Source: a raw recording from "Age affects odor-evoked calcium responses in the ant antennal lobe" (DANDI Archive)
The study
The authors image calcium in the antennal lobe of living clonal raider ants (Ooceraea biroi) during odour stimulation, and ask whether odour coding differs between young, nurse-like ants (about two weeks) and older, forager-like ants (about two months).

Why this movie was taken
It is one of many recordings with five general odorants, two alarm pheromones or paraffin oil solvent; it was not chosen for what it shows. This 20-day-old clonal line B worker (ie1-DsRed, ObirOrco-QF2, 15xQUAS-GCaMP6s) received 48% 3-hexanone, a general odorant, triggered from 2.4 to 7.4 s. GCaMP6s reports calcium in Orco-positive olfactory sensory axons in the glomeruli. Right lobe, two-photon; up is lateral, right is anterior, though the picture may be rotated or mirrored. Top row: mean of 4 planes 25-70 µm deep; bottom: 4 planes 85-130 µm deep. Left: fluorescence, contrast set separately per row. Right: dF/F against the first 3 volumes (dark grey no change, brighter a rise, black a fall). 40 volumes, 1.21 s apart, 0-47.18 s; 0.385 µm per pixel. Only 8 of 33 planes are used, so some glomeruli are missed. Planes were aligned in x and y only; depth shifts can cause flicker or mottling, and bleaching slow dimming.

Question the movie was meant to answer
Does fluorescence in the lobe change around 3-hexanone delivery, and if so where, when and for how long?

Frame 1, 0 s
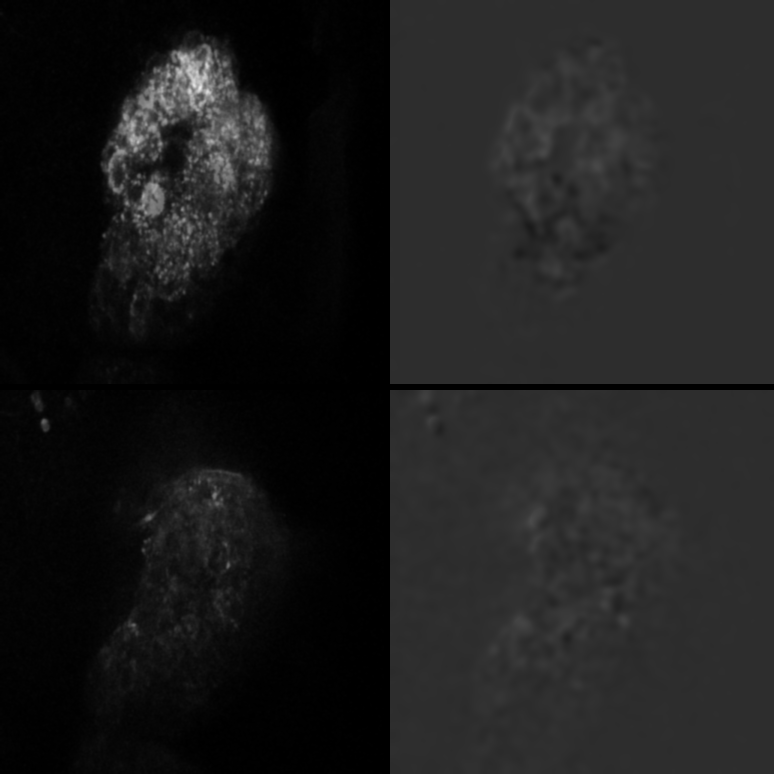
The antennal lobe is at rest before the odour arrives, its sensory axons showing only baseline calcium. In ants, each olfactory sensory neuron typically expresses one odorant receptor alongside the co-receptor Orco, and axons sharing a receptor converge on one glomerulus; the clonal raider ant has about 500. An odorant opens receptor-Orco cation channels in the antenna, spikes travel down the axon, and calcium enters its terminals to drive transmitter release onto projection neurons and local interneurons, which are unlabelled here. GCaMP6s therefore reports sensory input to the lobe, and 3-hexanone should reveal which glomeruli receive input from receptors it activates.

Resting GCaMP6s already outlines the neuropil. In the shallow planes, labelled terminals form granular, rim-like glomerular profiles, including one compact, bright glomerulus, around a dark core that probably holds few Orco-positive axons. Labelling is sparser in the deeper planes, though scattering probably contributes, and the rows are scaled separately.

Relative to baseline, of which this volume is part, the axons show only weak mottling. The darker patches in the shallow planes' presumed medial half follow no clear glomerular outline, so slight depth movement explains them better than inhibition. No glomerulus is evidently responding, giving a quiet reference for the stimulus.

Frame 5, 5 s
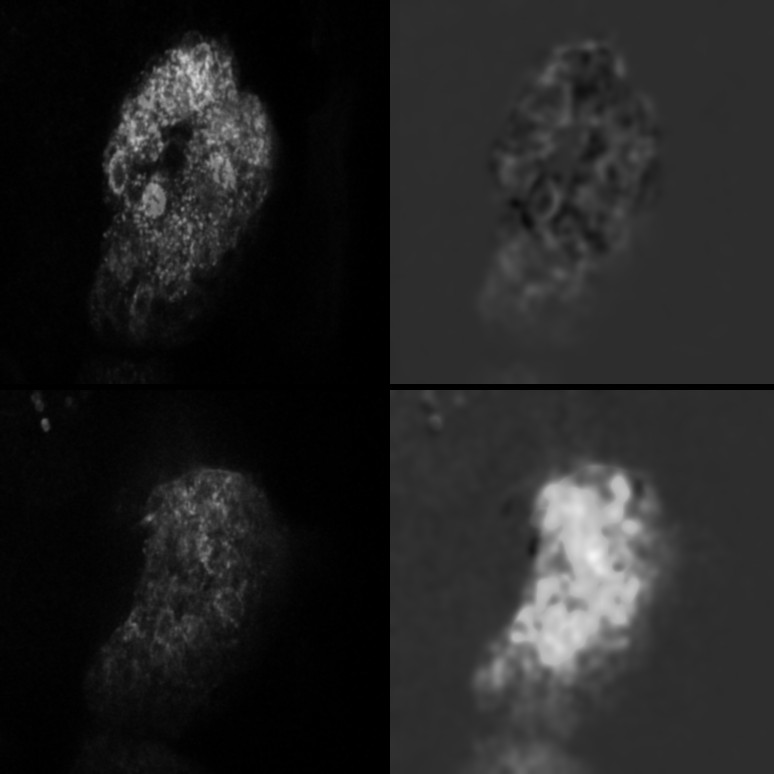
The Orco-positive axons show a strong calcium rise in the deeper antennal lobe during 3-hexanone delivery. Those axons stayed at baseline through odour onset at 2.4 s. At about 3.6 s a few compact, roughly glomerulus-sized patches rose faintly, and by 4.8 s these had joined a rise across most of the deep neuropil, where mean fluorescence is about 1.8 times rest. A delay of 1-2 s could reflect odour travel to the antenna plus slow GCaMP6s kinetics.

The concentrated ketone probably activates many receptor types, so neighbouring glomeruli merge in this four-plane average. Most shallow glomeruli show no clear response, only mottling and a weak rise at the presumed medial end, which argues against a global brightness change. Deep neuropil beyond the medial end, possibly the opposite lobe, begins to rise in the same volume. If it is that lobe, both antennae are probably reporting the odour at once.

Movement is a poor explanation for this rise. Structures outside the lobe shifted by about 1 µm at 3.6 s, which makes the faintest patches uncertain, but they are back near their baseline position at 4.8 s, when the deep axons jump. The same ant given solvent alone shows no deep rise, whereas a second 3-hexanone trial in it gives a closely similar deep pattern.

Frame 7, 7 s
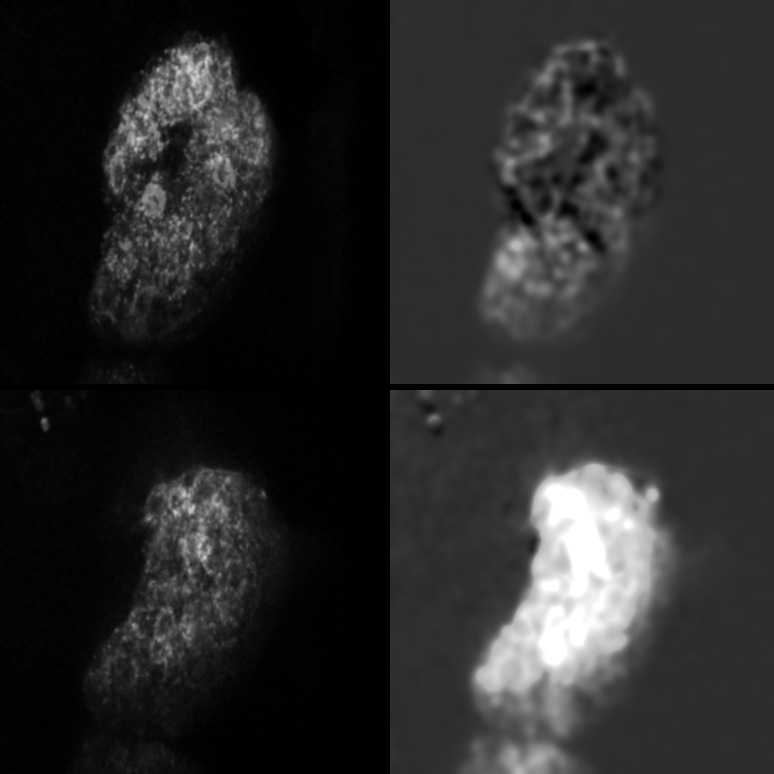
The deep-plane rise keeps building while 3-hexanone is still on, so receptor input is probably making terminal calcium accumulate. Mean deep fluorescence is now about three times rest. The rise has spread from the deep core to nearly the whole Orco-positive neuropil, including its edges and medial end, and is strongest in an elongated central band; neighbouring glomeruli blend, so no discrete set can be named.

Shallow axons are only beginning to join: the medial half gains granular terminals, while most of the lateral half is little changed. Black streaks among the medial terminals and the paired bright and dark edges on structures outside the lobe show slight displacement, by about half a micrometre. A shift that small mottles the bright shallow neuropil but is unlikely to triple the deep signal, and the shallow mean rises rather than falls. Another 3-hexanone trial in this ant shows much the same deep pattern and the same early medial and anterior shallow gains, so most of this rise is likely to be real odour-evoked calcium.

Neuropil beyond the medial end, possibly the opposite lobe, rises in step.

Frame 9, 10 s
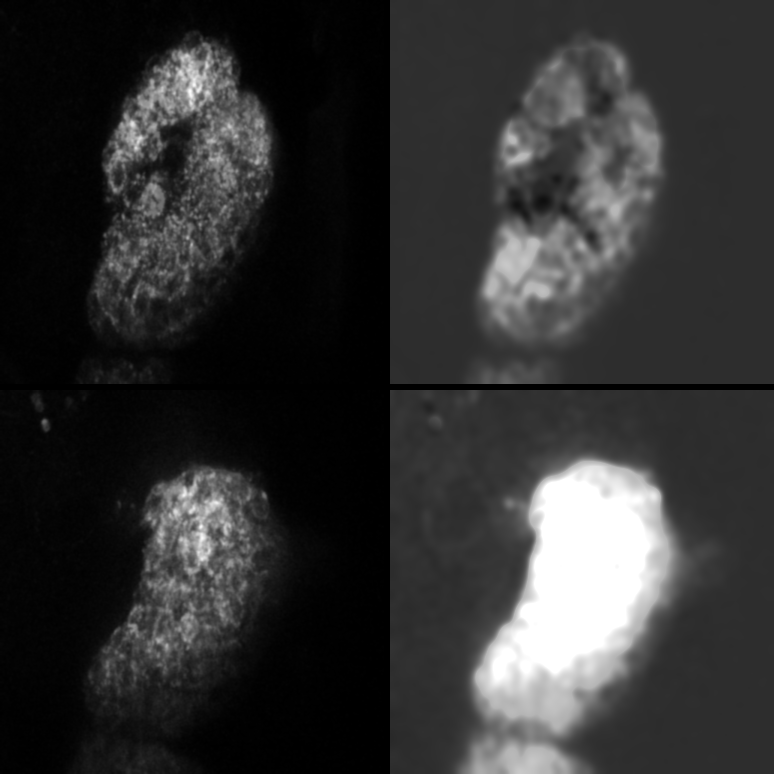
The Orco-positive axons keep gaining calcium signal after 3-hexanone ends at 7.4 s. The deep rise widens by 8.5 s and by 9.7 s takes in almost the whole deep neuropil, whose mean fluorescence is nearly five times rest. Lingering odour and slow GCaMP6s decay could explain persistence, but continued growth suggests that terminals are still receiving spikes or accumulating calcium. In other 3-hexanone recordings, from this ant and two others, deep calcium also peaks only after the valve closes, so a late peak is usual for this stimulus.

Shallow axons now join in: fine mottling gives way to smoother rises along the anterior side and in glomerulus-sized patches in the medial half and at the posterior edge. Labelled structures outside the lobe have nearly lost their paired bright and dark edges, so they lie closer to their baseline position just as the signal grows, although dark patches around the compact glomerulus still indicate some displacement.

Neuropil beyond the medial end brightens further, so input may be bilateral. Such breadth recurs in those other trials, which favours strong odour drive at this high concentration over a one-off abnormal discharge, though arousal could add to it.

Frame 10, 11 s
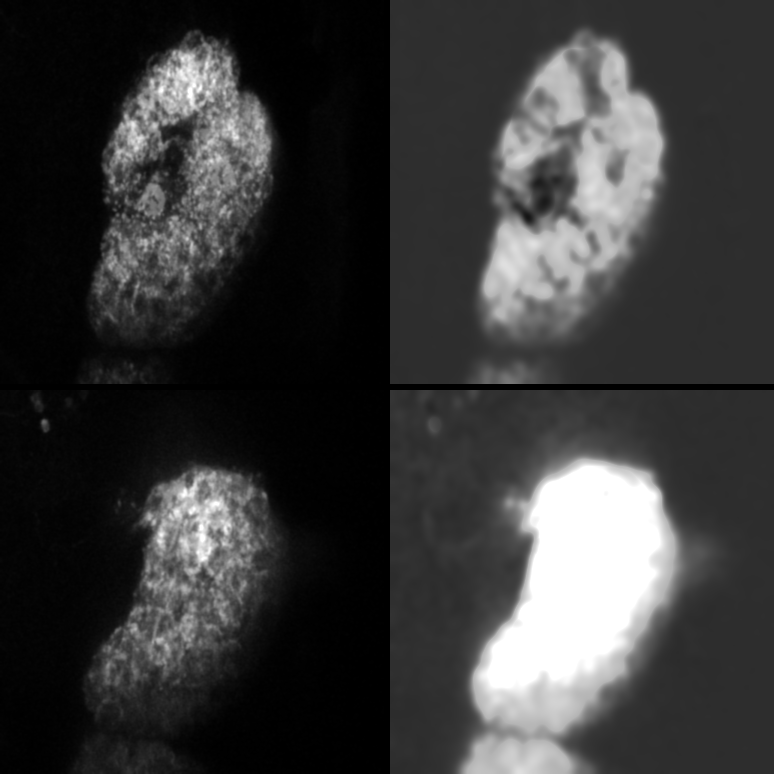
The calcium rise now sweeps through most of the shallow Orco-positive axons, about 3.5 s after 3-hexanone ended. Within one volume, the patches seen at 9.7 s have merged into a nearly continuous rise along the anterior side, the lateral end and much of the medial half. Slow GCaMP6s decay could prolong a signal but not recruit new glomeruli so late, so these terminals are probably still being driven or depolarized.

The deep signal extends further medially, and deep neuropil beyond the medial end, possibly the opposite lobe, also gains. Because both depths rise together while the shallow outline and compact glomerulus stay recognisable, a depth shift alone fits poorly. Black patches around the dark core and compact glomerulus still suggest displacement, not inhibition.

A few roughly glomerulus-sized islands and the shallow medial tip lag behind. Recruitment has run from deep to shallow and, within the shallow planes, from the medial half to the lateral end. The earlier, weaker pattern matched another 3-hexanone trial in this ant, so glomeruli with the most sensitive receptors may respond first and others join as odour lingers. General arousal or lateral excitation could also add late recruits; these frames cannot separate them.

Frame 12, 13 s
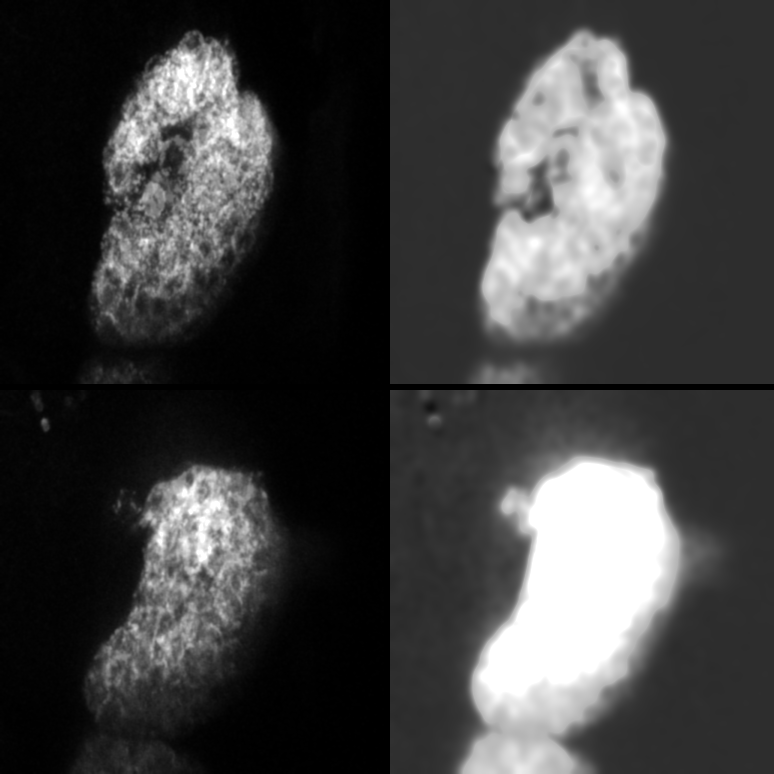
The calcium rise is becoming nearly lobe-wide, with shallow Orco-positive axons still gaining signal about 6 s after 3-hexanone ended. Most of the lagging, glomerulus-sized islands join by 12 s; afterwards the rise mainly strengthens and smooths, so recruitment is slowing. Fluorescence itself brightens along the anterior side and medial half, where labelled terminals form a network around darker gaps. Deep fluorescence is still creeping up, to about 7.8 times rest.

The compact glomerulus seems to be the main exception, changing little while its neighbours rise. Its interior is smooth and has nearly the same brightness at rest, here and in two other recordings from this ant, as if one plane already reaches the detector's ceiling. A rise there may simply be unmeasurable, so its apparent silence says little about its axons. The shallow medial tip also lags, so the response is broad but uneven.

The dark area around the core has shrunk, supporting displacement rather than inhibition there. Outside the lobe, paired bright and dark edges return, so some movement persists. A small cluster beside the deep posterior edge, which started to brighten at about 10 s, is now well above rest.

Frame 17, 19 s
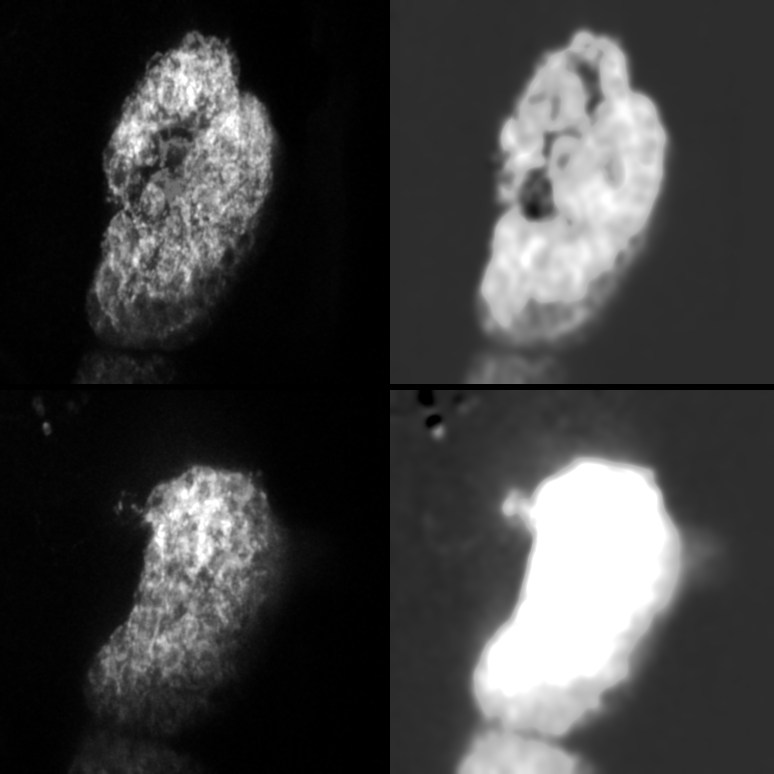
The Orco-positive axons hold a lobe-wide calcium plateau almost 12 s after 3-hexanone ended. Deep fluorescence peaked at about 16 s, at eight times rest, and has barely fallen; the shallow mean peaked at about 15 s, at 2.6 times rest, and is only slightly lower. So long a hold suggests that the terminals are still being driven or are slow to clear calcium. Lingering odour is a simple explanation, because slow peaks and long tails also follow 3-hexanone in other ants; sustained depolarization remains possible. Neuropil beyond the medial end stays elevated too.

The main change is local. From about 16 s the former place of the compact glomerulus shows a rounded patch near or below baseline, the adjacent posterior edge turns ragged, and a less-elevated cleft opens near the lateral end. Beside it a smooth profile has risen about fourfold since 10 s and now looks featureless, probably because its signal has reached the detector's ceiling; it could be a strongly driven neighbour or partly the same glomerulus shifted. Black edges strengthen around structures outside the lobe. Displacement plus that ceiling therefore explains the local loss better than inhibition, although reduced calcium cannot be excluded.

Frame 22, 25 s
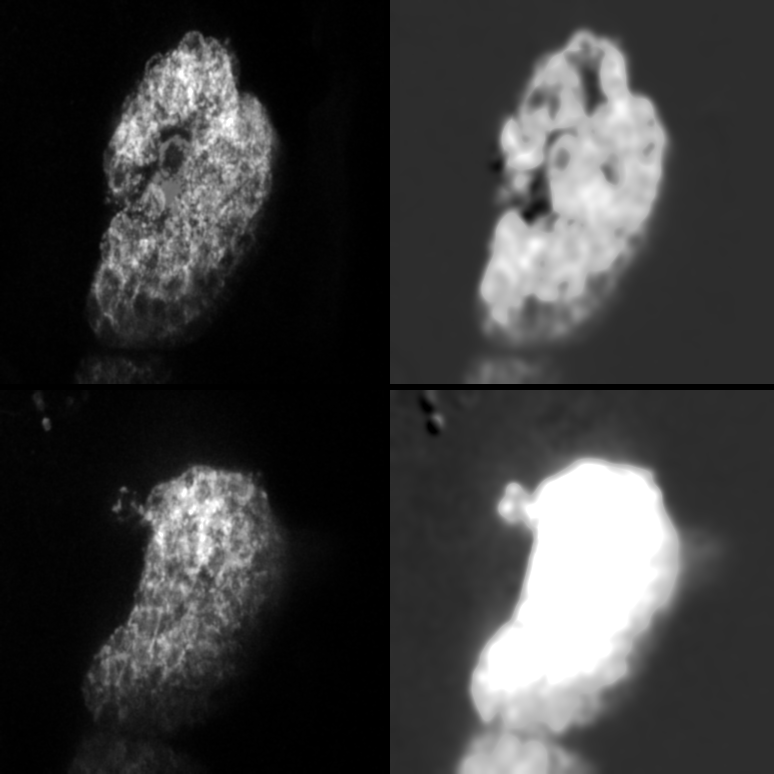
The Orco-positive axons have begun to lose calcium at both depths, almost 18 s after 3-hexanone ended, though the rise is still lobe-wide. Mean fluorescence has given up roughly a quarter of its shallow rise and about a seventh of its deep rise since the peak, and neuropil beyond the medial end fades as well. Clipping hides the deep decline in dF/F, but the fluorescence itself shows it from about 20 s. Calcium clearance is probably starting to exceed entry, although bleaching contributes. Most terminals still hold far more calcium than at rest, so some drive probably continues. Small, weakly elevated gaps open near the lateral end and along the anterior side.

The tissue also appears to move back and forth. The below-baseline patch at the compact glomerulus narrows, partly returns to its rounded form at 23 s, then narrows again, while structures outside the lobe shift in step. The lateral gaps also shrink at 23 s. This reversibility strengthens displacement over inhibition at the compact glomerulus, and means the new gaps are only weak evidence for glomerulus-by-glomerulus recovery.

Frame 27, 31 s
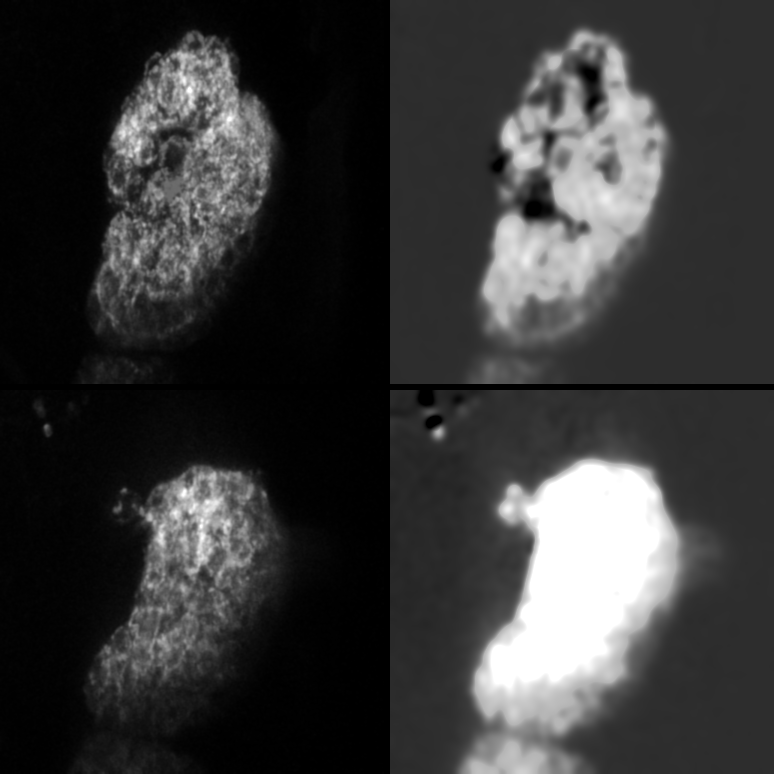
The Orco-positive axons are well into a slow recovery almost 24 s after 3-hexanone ended. Since the peak, mean fluorescence has lost nearly half of its shallow rise and about a third of its deep rise, and in the deep planes the saturated area now draws back from its anterior-medial edge. Calcium clearance exceeds entry, with bleaching contributing, but the decline takes tens of seconds, so the terminals are probably still being driven weakly or clearing calcium slowly.

A more abrupt change comes at about 29 s and persists. The lateral cleft falls below baseline at its centre, the dark patch at the compact glomerulus enlarges, and a branching gap opens beside it. Rounded glomerular outlines sharpen laterally while the structures outside the lobe shift by about 2 µm. Calcium returning to rest should not undershoot baseline so patchily, so the tissue has probably settled at a slightly different depth. These gaps are not good evidence of selective glomerular inhibition or recovery.

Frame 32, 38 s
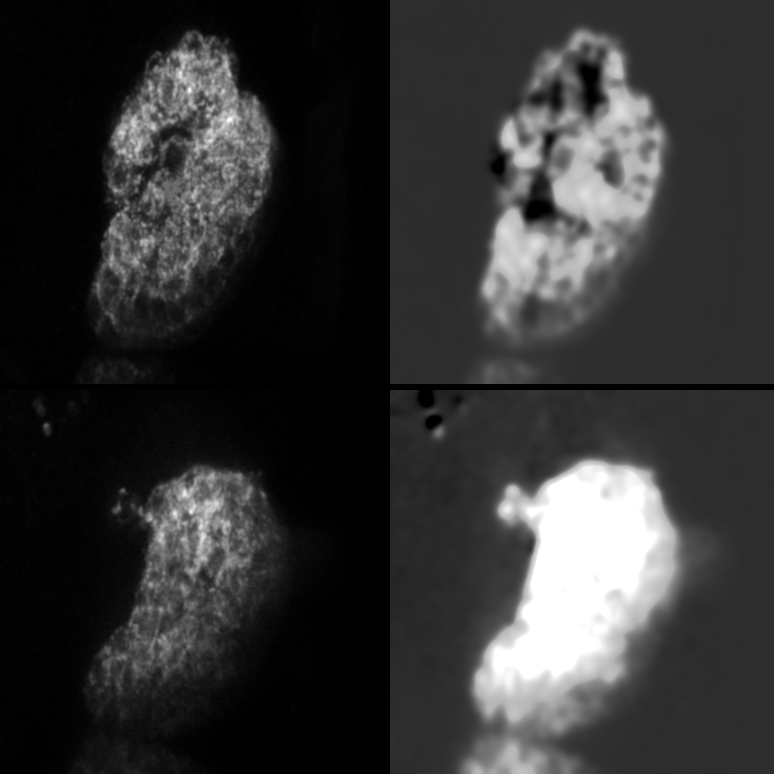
The Orco-positive axons keep losing calcium about 30 s after 3-hexanone ended, at a steady pace and at both depths; about half of the deep rise and rather more of the shallow rise has now gone. The shallow rise breaks into a patchwork: small gaps, some roughly glomerulus-sized, open along the anterior side and through the medial half, then deepen in place over several volumes. The medial tip and the neuropil beyond it also fade. In the deep planes fluorescence dims, the saturated area retreats along its anterior-medial edge, and from about 34 s less-elevated spots appear inside it.

Structures outside the lobe jitter by 1-3 µm meanwhile, but the gaps deepen progressively without following each jolt, so they fit recovery better than the abrupt ones at 29 s. Terminals are probably clearing calcium as their drive wanes, at different rates or from different peaks; bleaching may add to the dimming but should be smoother. Most axons remain above rest. The dark patch at the compact glomerulus and the lateral cleft persist, still best explained by displacement.

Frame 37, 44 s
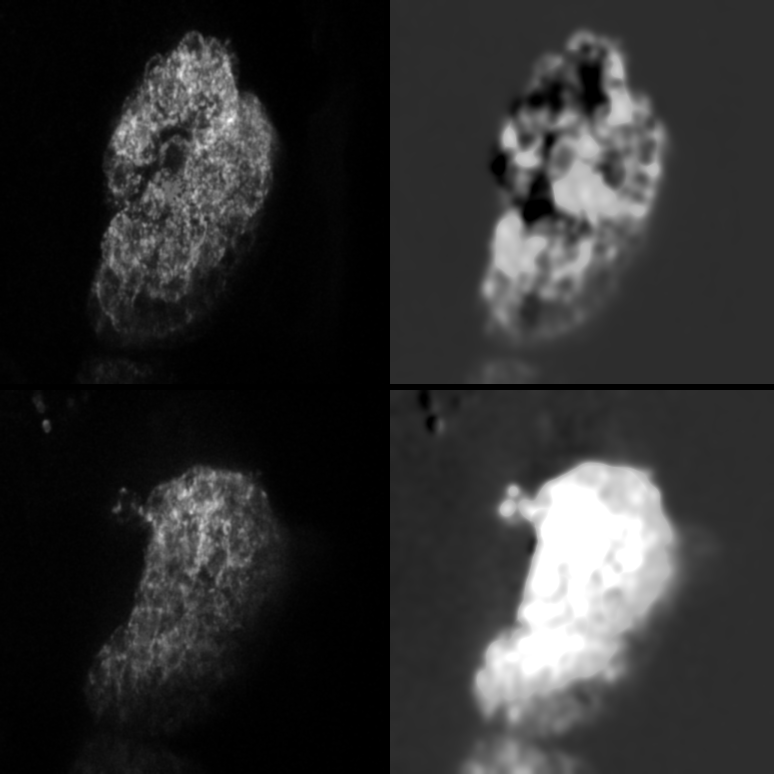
The Orco-positive axons continue to recover at both depths, about 36 s after 3-hexanone ended. In the shallow lobe the gaps seen at 38 s deepen and merge over successive volumes, leaving the strongest calcium in a central patch and the posterior part of the medial half. In the deep planes the anterior margin drops out of saturation and the less-elevated spots multiply inside it. The elongated central region, among the first to rise, stays saturated longest, probably because it peaked higher or is still being driven.

The posterior side of the lateral end now sinks below baseline, although the lobe's outline and the black patch at the compact glomerulus barely change. The tissue there was probably already displaced, and waning calcium no longer offsets that loss; bleaching may add to it, so inhibition need not be invoked. This gradual, uneven decline supports slow calcium clearance or fading drive, but most deep terminals remain far above rest.

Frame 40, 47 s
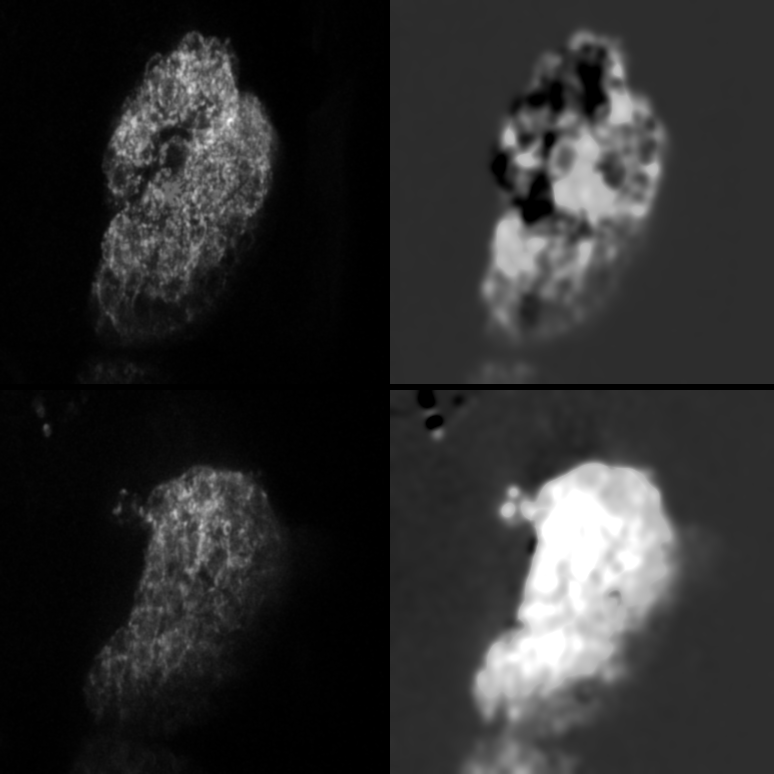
The Orco-positive axons are still clearing calcium slowly when the recording ends, almost 40 s after 3-hexanone went off, so recovery is incomplete: deep fluorescence is still about three times rest. In the deep planes the saturated area contracts further, less-elevated spots join along its anterior side, and one small spot there falls to about baseline. The shallow response fades only slightly: gaps on the anterior side deepen while the central patch and posterior medial half stay high. Structures outside the lobe shift at 45 s and stay shifted, so the small growth of black patches at the lateral end again suggests displacement, with bleaching probably adding to it.

Overall, calcium began rising at depth about 1 s after odour onset, became nearly lobe-wide after offset, peaked at about 15-16 s, then waned slowly and unevenly. The timing and the early pattern fit an odour trigger: the same ant shows no rise with solvent alone, and 3-hexanone evokes a similar deep-weighted rise in a second trial and in two other ants. This trial is the largest and slowest to recover of those four, so lingering odour, prolonged depolarization or slow calcium clearance probably adds to the receptor-driven response.

